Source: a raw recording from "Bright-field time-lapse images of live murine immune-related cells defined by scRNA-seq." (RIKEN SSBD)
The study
The depositors filmed single live mouse cells in bright field, then isolated each with an automated cell picker and profiled it by single-cell RNA sequencing, which gave its type. One set covers three cell lines (T cell, leukemia, hematopoietic progenitor); the other covers primary CD4+ T, CD8+ T and B cells from blood.

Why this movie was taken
It is one of many recordings pairing a cell's live appearance with its sequenced type. This cell was assigned to the hematopoietic progenitor line; the lines were apparently imaged as a mixture (inferred from the file name). Nikon Ti2-E inverted microscope, 20x objective, transmitted light, one focal plane, no fluorescent marker: grey levels are optical contrast and depend on focus. 30 frames, 1 min apart, 0 to 29 min. The field is a 32 x 32 µm crop, enlarged 4x to 0.08 µm per pixel, with fixed contrast and no frames dropped or averaged. The crop appears re-centred on the cell in each frame, so travel across the dish cannot be read. No treatment or stimulus is recorded; medium, temperature and substrate are unknown. It was not chosen for any event.

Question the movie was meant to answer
What do this cell's outline, size and internal texture look like over 29 min, and do they change?

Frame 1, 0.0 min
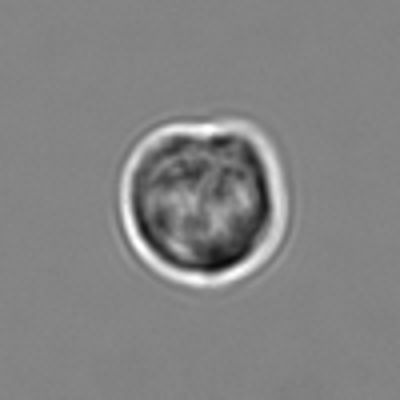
This hematopoietic progenitor is a blood-forming cell grown as a line, of a kind that in culture typically grows in suspension and divides often. In such cells a large nucleus usually fills most of the volume, leaving a thin layer of cytoplasm with mitochondria and vesicles. Beneath the membrane, an actomyosin cortex pulls against internal pressure; even tension keeps the cell round, while local weakening or contraction lets the surface bulge, fold or crawl. The recording asks how steady that surface and interior are over 29 minutes, before sequencing identifies the cell.

At the start the cell appears intact and turgid, about 12-13 µm between the crests of its bright refractive rim. It is not a perfect sphere: a shallow notch interrupts one side, next to a low shoulder, and the adjoining flank is slightly angular. The cortex may be under uneven tension there. This frame, however, probably averages two exposures that nearly coincide, so a slight mismatch could also make the notch, and the thin curved line beneath it could be a second rim, a nuclear envelope or a fold. I see no cleavage furrow across the cell, detached fragments or large blebs, so nothing here indicates cytokinesis or death.

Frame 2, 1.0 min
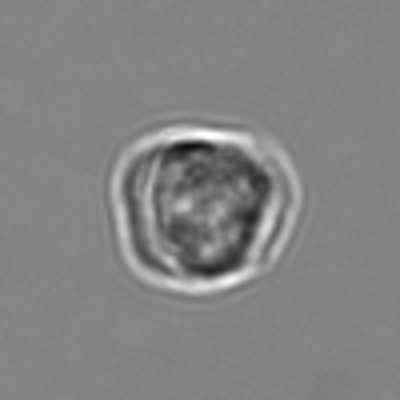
The cell has most likely shifted by about 2 µm between two exposures averaged in this frame, so it is probably only loosely held; it has not clearly pushed out blebs. Two rounded outlines, each about 12-12.5 µm across, overlap, as would happen where adjoining microscope fields are blended. The smooth crescents on opposite flanks are places where only one copy of the cell lies, so they look pale; the textured core between the sharp inner arcs is where both copies lie. Each arc is therefore probably the refractile edge of one copy, rather than old cortex at a bleb's base or the nuclear envelope.

Each outline keeps the width the cell had at the start, so the extra 2 µm along one axis is displacement, not swelling or protrusion. Drift, rolling or crawling could carry a suspended cell this far in the interval between exposures, whose length is unknown; imperfect alignment of the fields could add to it. A small bleb could be hidden in such an overlay, and the interior pattern cannot be assigned to either position. No furrow or fragmentation is visible.

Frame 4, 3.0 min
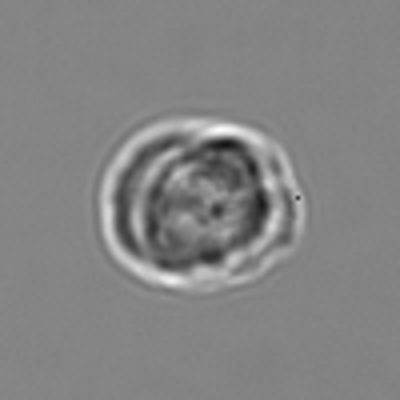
The cell continues to appear in two overlapping positions, so it is probably still moving a little within each time point instead of growing protrusions that travel around its edge. The two outlines lie about 1.5-2 µm apart at 2 min and about 2.4 µm apart at 3 min, each still 12-13 µm across. The crescents narrow and widen with this separation, and they shift around the rim because the direction between the copies turns by roughly 20-30°. A steady misalignment of two fields would not vary in this way, so movement of the cell, or alignment that differs between time points, must contribute.

Some surface shape does seem to be the cell's own. At 2 min a shoulder stands beside a shallow notch, and at 3 min one outer flank, where only one copy lies, is scalloped on a scale of about 1 µm. Its cortex is probably under uneven tension there, with small ruffles, folds or low blebs that this view cannot separate.

The core's new pattern, including a dark spot, mixes two views of the interior and cannot be read as organelle movement. Nothing indicates division or lysis.

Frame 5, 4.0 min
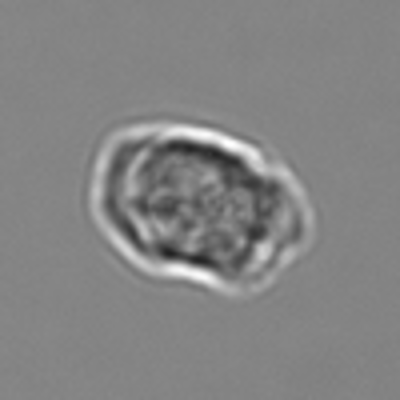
The cell is probably less round now, but most of its apparent stretching comes from seeing it twice. Two copies lie about 2-2.5 µm apart along the long dimension, so the rise from about 16 to 18 µm does not measure elongation of one body. Displacement alone does not explain the flanks: they draw in to roughly 11 µm at mid-body, one straight and the other slightly concave, whereas copies of a round cell shifted lengthwise would keep a width of about 12.5 µm. In at least one exposure the body was therefore probably angular or drawn in along its sides, as contraction of the cortex there could do; a tilted, uneven cell would look similar.

The smooth crescent at one end and the fuller, notched end opposite are regions where one copy extends beyond the other, so they do not show a bleb being refilled or organelles moving in. The notched end has an irregular rim, which hints at a rough surface.

The finer interior grain may simply be two textures added together. The indentations are shallow and not directly opposite, so they do not suggest a cleavage furrow.

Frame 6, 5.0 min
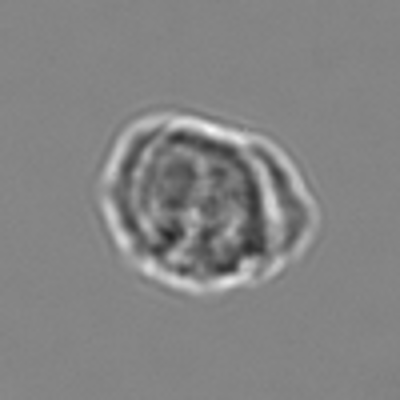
The cell has lost its concave flank and looks fuller at mid-body, so the drawn-in shape at 4 min was brief. That flank now bows outward, and the width rises from about 11 to 13 µm, close to the cell's usual diameter. Cortical tension along the flank probably fell, although rolling could also present a rounder profile.

The overall length stays near 17-18 µm because two copies of the cell still overlap, now about 2.5-3 µm apart. The sharp, continuous arc at one side of the core is most simply the edge of one copy, and the clear zone beyond it is the other copy standing alone; neither shows a protrusion from which organelles have withdrawn. The blunt point between fairly straight edges is nevertheless part of one outline, so in that exposure the cell probably had an angular corner, from uneven cortical tension or a surface fold.

Dark grains cluster near the relaxed flank, beside a smoother region. Because the interior is a sum of two views, I cannot call either an organelle cluster or the nucleus.

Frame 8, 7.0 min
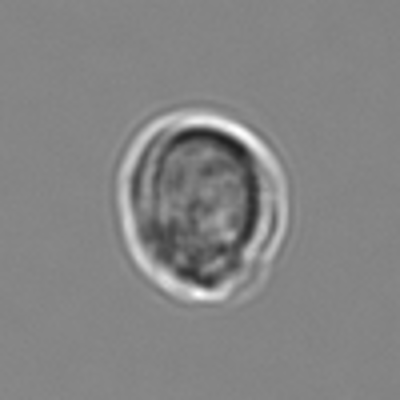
The two views of the cell lie apart at 6 min and draw closer by 7 min, so the apparent expansion and retraction of two clear lobes is mostly a change in how far the cell moved between exposures. At 6 min broad single-copy zones flank a core about 8 µm wide. At 7 min the copies are only about 1.5 µm apart, leaving thin rims, and the outline shortens from about 17 to 13.5 µm along that axis. Neither bleb growth nor pulling by new cortex is needed to explain this, and no cytoplasm has to be displaced into cell height.

With the copies nearly coinciding, the cell's own form is easier to judge: it is a compact oval, longer in one direction by about 2 µm, with a step on one side. Part of that oval may be residual displacement, but its long axis is not simply the direction of the shift, so the body was probably somewhat elongated, from uneven cortical tension or a tilted view.

Dark grains lie at one end of the core beside a smoother region, but no label or single clear view shows whether they are clustered organelles. There is no sign of volume loss, lysis or a furrow.

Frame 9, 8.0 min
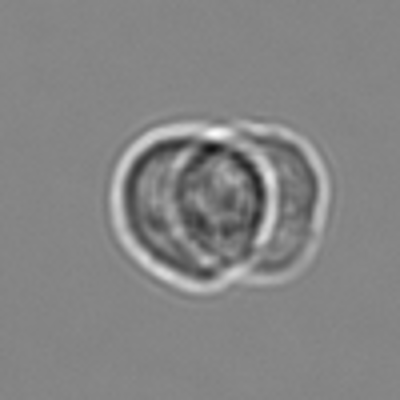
The cell is most likely a compact, nearly round body seen at two places about 4 µm apart, so it has moved farther between exposures than before; it has not re-expanded two blebs. Each of the two outlines closes as a circle about 12.5 µm across, the size of the whole cell. The lens-shaped core is where they overlap, and the lobes, each 4-5 µm deep, are the parts that do not. The same sum explains why the lobes hold faint texture and a dark patch: they show the ordinary interior at reduced contrast, not organelles entering fluid-filled blebs.

One copy is roughly twice as strong as the other. Two partly stacked cells would also give overlapping circles, but each cell standing alone should keep the full rim contrast seen at the start, and here the rims are paler. The notches where the circles cross are therefore not an ingressing furrow, and cytokinesis is not supported.

Each outline is smooth and nearly circular, so the cortex is probably under fairly even tension at this moment. A displacement of 4 µm fits a weakly attached cell drifting or rolling, though imperfect alignment of the fields may add to it.

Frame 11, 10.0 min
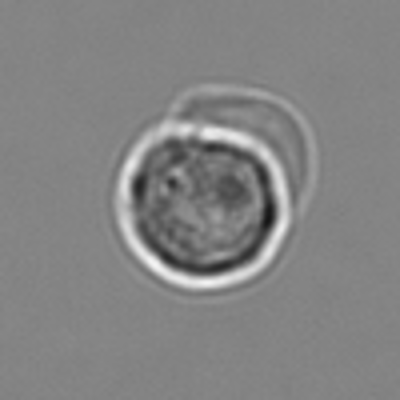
The cell now reads as one rounded body about 12.5 µm across, because one of its two views has come to dominate. The pale cap beside it has a whole-cell curvature and is most simply the weaker view, displaced about 5 µm at 9 min and about 4 µm at 10 min. It contributes roughly a quarter of the contrast at 9 min and less at 10 min, so it looks nearly textureless without being a fluid-filled bleb. The short, oblique line inside the body at 9 min is where the weaker view's far edge would cross it, and by 10 min that edge is too faint to see. No barrier broke down, and there is no evidence that contents mixed.

The direction from the body to the weaker view has turned by about 40° since 8 min. That is a change in where the cell lay between exposures, and does not by itself show rotation of the cell.

The body's refractile edge is continuous and its outline nearly circular, with a small step near the cap's base at 9 min, so its cortex appears intact and fairly evenly tensed. At 10 min it shows a dark granule and a diffuse dark patch, perhaps a nucleolus, with no cleavage furrow.

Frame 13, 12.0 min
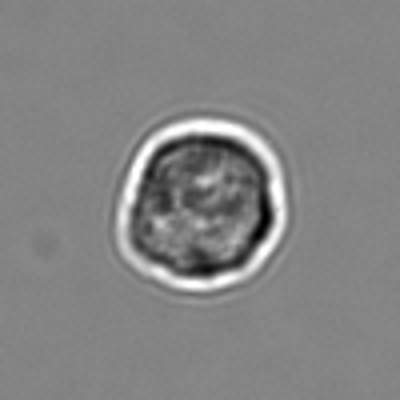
The cell keeps a compact body while the pale cap beside it fades out at constant size, as expected if the weaker of two averaged exposures is losing its share of the image. At 11 min the cap still reaches 3-4 µm beyond the body with a much fainter outline; by 12 min it is essentially gone. Its fading is therefore not good evidence for a bleb being pulled in, or for cytoplasm leaking through damaged membrane. The body keeps a complete, strongly refractile edge and stays about 13-14 µm across, so nothing suggests injury.

With almost a single view left, surface changes can be assigned to the cell itself. One flank flattens by 11 min, and shallow dents mark the edge by 12 min, so the outline is less even than the near-circle at 10 min. Actomyosin tension probably differs around the cortex, with slightly firmer stretches pulling flat between low bulges, though rolling of an uneven cell could turn the same features into profile.

The interior becomes coarser and more contrasted. Losing the second view can sharpen texture, and organelle movement or focus may add to it. No furrow or fragmentation is visible.

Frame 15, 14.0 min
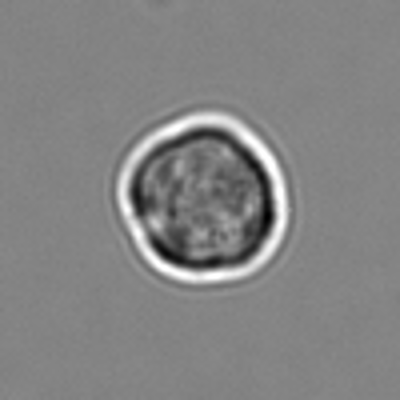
The cell holds a compact, single body and makes no large bleb, while its cortex is still being remodelled. By 13 min most of the small dents have smoothed out, leaving a rounder outline with faint facets. By 14 min the cell is angular again, with a low, rounded shoulder between two flattened flanks and another flat stretch nearby. Local actomyosin tension is probably shifting around the edge, at too low an amplitude to detach membrane. Rotation in the focal plane alone would not smooth the outline and then reshape it, although a cell that tilts could show a rounder and then a more angular side.

Width stays at 13-14 µm and the rim remains strongly refractile, so the body shows no sign of swelling or lysis. Only one outline is visible in both frames, so these low facets can be read as the cell's own shape.

The coarse interior contrast of 12 min softens by 13 min and becomes finer by 14 min, so it was probably a passing effect of organelle movement, rolling or focus. No furrow is visible.

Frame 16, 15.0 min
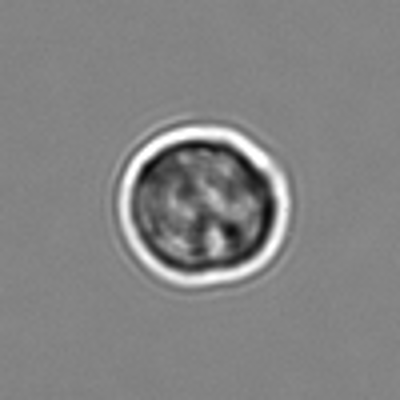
The cell draws in the low shoulder and becomes rounder, so its cortex is still remodelling. The flattened flank opposite the shoulder has bowed outward, and the cell has shortened by nearly 1 µm along the shoulder's axis, while its width stays near 13.5 µm. Cortical tension has probably evened out over much of the surface, though rolling could also have turned the shoulder out of profile. One flank remains straight and ends in a small step, and a shallow dent marks the edge elsewhere, so tension is probably still uneven there.

The interior has become coarse again, with a dark spot about 1 µm wide beside a brighter patch near the dented edge. The coarse contrast I called passing at 14 min therefore recurs. The spot could be a granule or vesicle, and the pattern could reflect organelle movement, rotation or focus. The continuous refractile rim gives no sign of lysis, and no cleavage furrow is visible.

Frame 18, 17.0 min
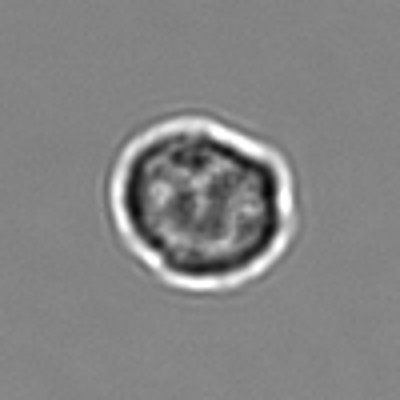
The cell's cortex becomes more uneven again, so the rounding at 15 min did not last, although no clear bleb forms. By 16 min several straight flanks meet at distinct corners. By 17 min most of the outline is rounder, but one long flank is flat and a short step indents the nearly opposite side. Contractile tension is probably redistributing along the actomyosin cortex, with low bulges between tighter stretches. The cell may also have rolled: from 16 to 17 min, a flat flank and a dark interior patch could both have turned the same way by about 50°.

The outline gains roughly 1 µm in both directions by 17 min. The cell may have flattened or begun to swell, but its rim is also thicker and softer, so a focus shift could account for this. The dark spot from 15 min cannot be followed reliably, which makes a fixed granule uncertain. The indentations are shallow and no boundary joins them, so cleavage is not supported.

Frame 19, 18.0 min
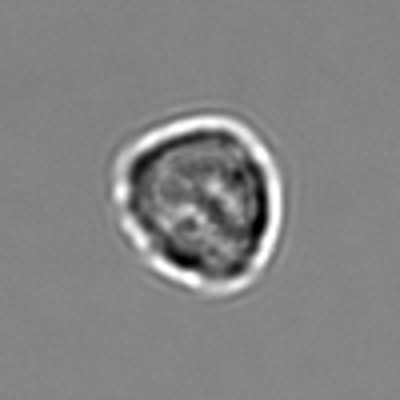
The cell's cortex reshapes the body from nearly round into a blunt, three-cornered form within a minute, still without launching a large clear bleb. One long flank, about 8 µm, has flattened where the short step lay at 17 min, and its edge is slightly stepped; a neighbouring flank has straightened too, while the far side is more evenly curved. Actomyosin tension has probably risen along the flattened stretches, leaving cytoplasm to round out the corners between them, though a cell of uneven shape that rolled could show a similar profile.

Some rotation is plausible: the dark grains near the edge at 17 min may be the compact dark spot now about 50° around, but their identity is uncertain. The previously flat flank has no clear counterpart there, so simple turning in the focal plane is not enough.

The cell narrows from nearly 15 to 13.5 µm while its other dimension stays near 14 µm, which argues against the progressive swelling considered at 17 min. The refractile edge remains largely continuous, without signs of lysis or a furrow.

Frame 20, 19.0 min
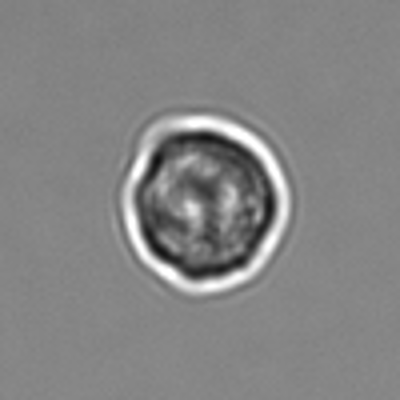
The cell evens out its cortex and rounds up from the three-cornered form, so the flattening at 18 min was another brief tension change. The long, stepped flank has lost its straight edge, and what remains is a low shoulder beside a shallow concavity about 2–3 µm long, with a few faint facets on the far side. Actomyosin tension has probably eased along most of that flank, persisting locally at the concavity. No clear bleb forms.

Rolling probably contributed: a corner next to the old flat flank and the shoulder now, and the dark spot and a weaker cluster of grains near the edge, would both match after a turn of roughly 50° in the same direction. Turning alone would not round out the flank, though the grains' identity is uncertain.

The outline still spans about 13.5 by 14.5 µm, so the reshaping brings no evident swelling. The more uniform refractile rim fits an intact surface, and the new pattern of bright and dark interior patches shows no boundary suggesting division.

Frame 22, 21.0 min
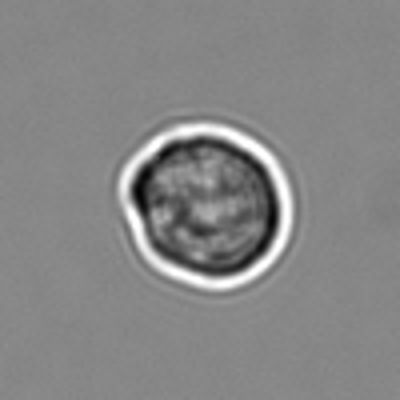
The cell carries a small, low bulge at 20 min, and at 21 min rolling has probably brought it round into view as a blunt corner beside a shallow concavity. The bulge spans roughly 5-6 µm of one flank but rises only about 1 µm, with a pale rim and a step at its base, as expected of a small bleb or fold where the cortex yields locally. From 20 to 21 min the outline and the interior pattern both match best after a turn of about 50° in the same direction, and that turn places the bulge where the corner lies.

The protrusion has therefore probably persisted for at least a minute instead of being pulled in. Its pale rim has become bright, and the concavity at its base is clearer, so it probably came into better focus or filled with denser cytoplasm; separate retraction and a new corner cannot be excluded at one-minute sampling. Its link to the 19 min shoulder is uncertain.

The cell stays about 13-14 µm across, without evident swelling. A dark spot about 1 µm wide at 20 min gives way to a broader, curved dark band by 21 min, through rolling, organelle movement or focus; no furrow accompanies it.

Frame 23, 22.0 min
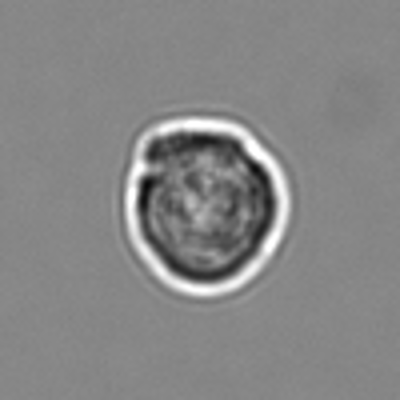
The cell's small protrusion has probably broadened into a low cap about 9 µm wide and 1-2 µm high, so its cortex now yields over a wider stretch than at 20-21 min. The cap is dark and grainy like the body, and no continuous arc separates it from the body. Organelle-bearing cytoplasm has probably filled it, with contractile cortex pinching its base, although a surface fold could look similar. A bright cleft reaches inward at one edge, and a shallower dent marks the other.

Rolling probably carried it here: the blunt corner and concavity at 21 min match the cap's corner and cleft after a turn of about 40°. Turning alone does not readily explain the deeper cleft or the more distinct dent on the other side, so the surface was probably reshaped as well.

The cell lengthens from about 13.5 to 14 µm while narrowing from 14 to 13 µm, so it reshapes without evident swelling. The indentations flank an off-centre cap, and no boundary crosses the body, so cytokinesis remains unsupported. The curved dark band is no longer recognisable, so it was probably not a fixed structure held in focus.

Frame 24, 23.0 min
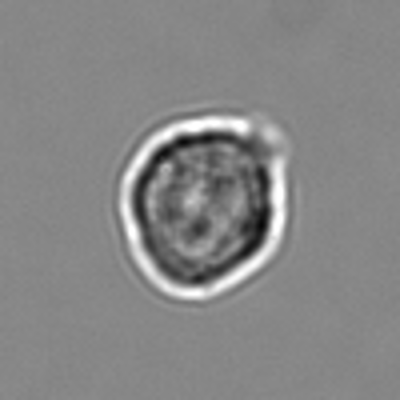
The cell no longer shows its broad, grainy cap and yields instead over a much smaller patch of cortex. The cap's inward cleft is gone and that flank is smooth, as expected if actomyosin contracted the cap back or a surface fold opened out, although rolling could have hidden it.

Close to where the cap's shallower dent lay, a pale bump now rises about 1 µm, interrupting the refractile rim for roughly 3 µm. It is probably a small bleb filled with dilute cytoplasm, since it has little contrast or texture. It may be new, or it may be what remains of the cap after it shrank and the cell turned by roughly 50° more; the interior pattern does not settle this. A local membrane leak, a bleb above or below focus, or an attached vesicle could look similar.

The rest of the rim is intact and the body remains about 13 by 14.5 µm, so there is no sign of general lysis or swelling. A flank far from the bump has straightened over 6-7 µm, suggesting that tension shifted there. A dark spot, possibly a granule, is again in view; no furrow is visible.

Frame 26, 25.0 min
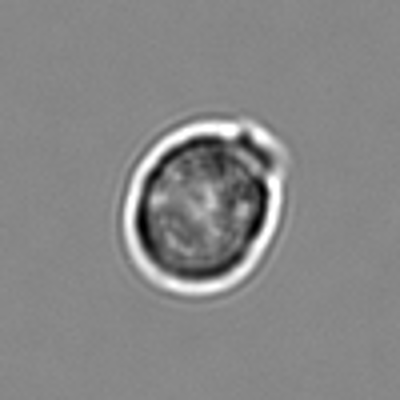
The cell keeps its small bleb for at least two more minutes and fills it. By 24 min the pale bump has grey, grainy contents continuous with the body and a bright refractile rim, so denser cytoplasm probably flowed in. This weakens the leak and attached-vesicle alternatives at 23 min, although better focus could also sharpen the rim. The body turns little over these minutes, so this is most simply one bleb held in place. In other blebbing cells retraction typically takes 1-2 minutes [PMC4632591], so this one is long-lived or is being renewed between frames.

By 25 min the bleb is a low cap 4-5 µm wide, and a thin arc now separates it from the body. Because no arc was visible at 24 min, it may be newly assembled cortex or a fold across the base rather than old cortex left behind; tilting into focus is also possible.

Elsewhere, the straight flank of 23 min rounds out while a concave stretch appears near the bleb at 24 min and smooths by 25 min, so tension probably keeps shifting. The body stays about 13 by 14 µm, without swelling or a cleavage furrow.

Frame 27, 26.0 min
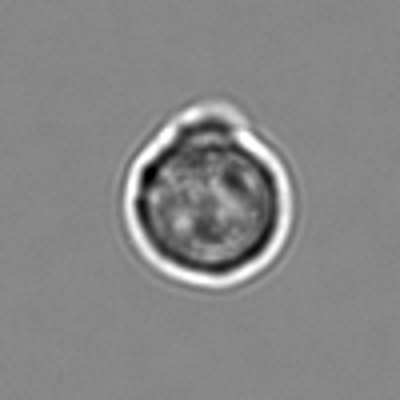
The cell carries the same small bleb into at least a fourth minute and slightly enlarges it instead of retracting it. The cap is now about 5–6 µm wide and rises roughly 1.5 µm. It sits about 45° further round the edge, most simply because the cell rolled, although one bleb shrinking as a neighbour grew would look similar.

The arc across its base persists as a dark line beneath a pale, lens-shaped zone, so the tilting explanation from 25 min is less likely. It could be cortex or a membrane fold, and I cannot tell whether it closes off the bleb. The flanks on both sides have straightened over 3–4 µm, with a sharp step at one side of the base, probably because contractile cortex is pulling tight there and holding the cap out.

The body stays about 13 µm wide with an intact refractile rim, so there is no sign of lysis or swelling. Two dark patches have appeared inside, through organelle movement, rolling or focus, and no furrow crosses the body.

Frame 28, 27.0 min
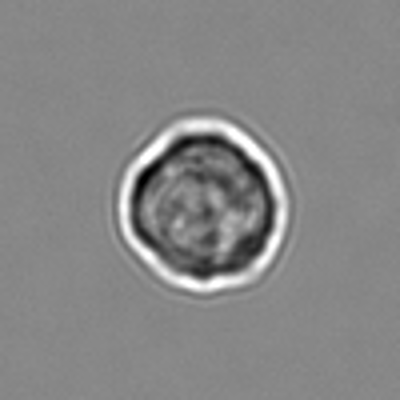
The cell has taken its small bleb back into the body after carrying it from 23 to 26 min. An actomyosin cortex that built up beneath the bleb membrane has probably now pulled it in, although nothing here reports myosin or actin. A blunt corner about 4 µm wide remains where the cap stood, between the same two straight flanks, and the cell has shortened by nearly 1 µm along that axis while its width stays near 13.5 µm. The outline and interior keep almost the same orientation, so in-plane rolling contributed little, although tilting could still have hidden the cap.

The basal arc has gone and the refractile rim is continuous. The bleb therefore probably stayed connected to the cytoplasm, with the arc a temporary cortex or fold; no detached fragment is visible.

Opposite, the rim has a small cusp, and another flank has straightened, so cortical tension is still uneven. Dark material has appeared near that edge, through organelle movement or focus. Swelling, lysis and a furrow are not evident.

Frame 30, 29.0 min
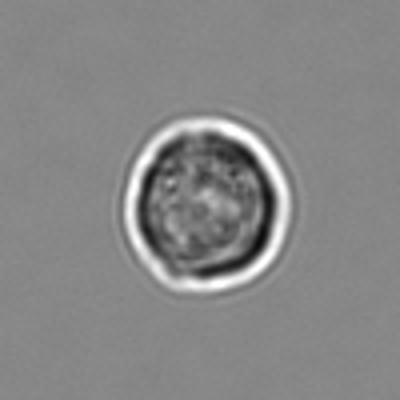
The cell smooths its outline after taking in the last bleb and ends the recording rounded, with only small-scale cortical activity. By 28 min the cusp is gone and the blunt corner has softened, though one flank stays straight. By 29 min that flank ends in a low corner about 2-3 µm wide, where the dark inner rim is interrupted. This may be a starting bleb, a fold or a local tension difference; the movie ends too soon to tell.

A pale central patch keeps roughly its place from 28 to 29 min, so little in-plane rolling is needed, although the surrounding grains change through movement or focus. A thin arc beneath one flank could be nuclear envelope or a fold.

The cell still measures about 13 by 14 µm with a continuous refractile rim, without evident swelling, lysis or furrow. Since about 12 min, when single outlines became readable, it has kept this size while facets, corners and a few low bulges came and went. The cortex therefore probably stays mildly active throughout; no shift from vigorous to quiet blebbing is shown.

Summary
The progenitor behaves like a compact, pressurised cell enclosed by a mildly active cortex and only loosely held to the dish. Where cortex weakens or membrane lifts off, cytoplasm probably pushes out a low bleb that new actomyosin later pulls back. This mechanism is inferred from shape, since nothing was labelled.

From 0 to 11 min the frames almost certainly average two exposures, probably where neighbouring fields were blended. The cell is seen twice, with copies nearly coinciding at 0 min, about 1.5-3 µm apart through most of 1-7 min and 4-5 µm apart at 8-10 min. The broad crescents, arcs and stretching to 18 µm are mostly this overlay, and the pale cap that fades by 12 min is the weaker copy. Large blebs are not shown, though the body was sometimes angular, as at 4 min. From 12 to 19 min flat flanks, corners and shoulders came and went. A low bulge at 20 min was probably carried round by rolling and broadened into a grainy cap at 22 min. A small bleb was present from 23 to 26 min and gone at 27 min. The cell ended rounded. No cleavage furrow or lysis was visible.

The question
The movie answers this partly. From 12 min the outline can be trusted and changes modestly: small facets at 13-19 min, low bulges at 20-26 min, rounded at 29 min. Before that, outline detail is uncertain, but each copy is about 12-13 µm between rim crests in the frames where two round outlines are clear, as later. The whole body spans about 13-14 µm, with no lasting change in projected size; volume cannot be judged because height is unseen. The interior stays mottled, but its grains and patches change between frames. Organelle movement, rolling and focus cannot be separated in one unlabelled plane, and early textures are sums of two views, so texture is answered least well. One cell cannot show what is typical of this line.

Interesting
1. The cell lies several µm apart in two exposures of the same time point. The doubling is well supported: background grain is about a quarter weaker while it lasts, as averaging predicts, and two other recordings of this line show the same. Whether the shift is drift, rolling, crawling or field alignment is unknown. Test: inspect the unblended fields, their acquisition times and stage positions.

2. A protrusion seems to persist from 20 to 22 min while the cell turns by about 90°, and the 23-26 min bleb may be its remnant or a new one. The turn is fairly well supported, the link to the later bleb is not. Test: film every few seconds with a membrane dye and z-stacks.

3. A thin arc appears under the small bleb at 25-26 min and vanishes as the bleb goes. It may be new cortex or a fold. The arc is clear, its identity uncertain. Test: image F-actin and myosin with a membrane marker, with and without a ROCK inhibitor, and photobleach cytosolic GFP in the bleb to see whether it exchanges with the body.

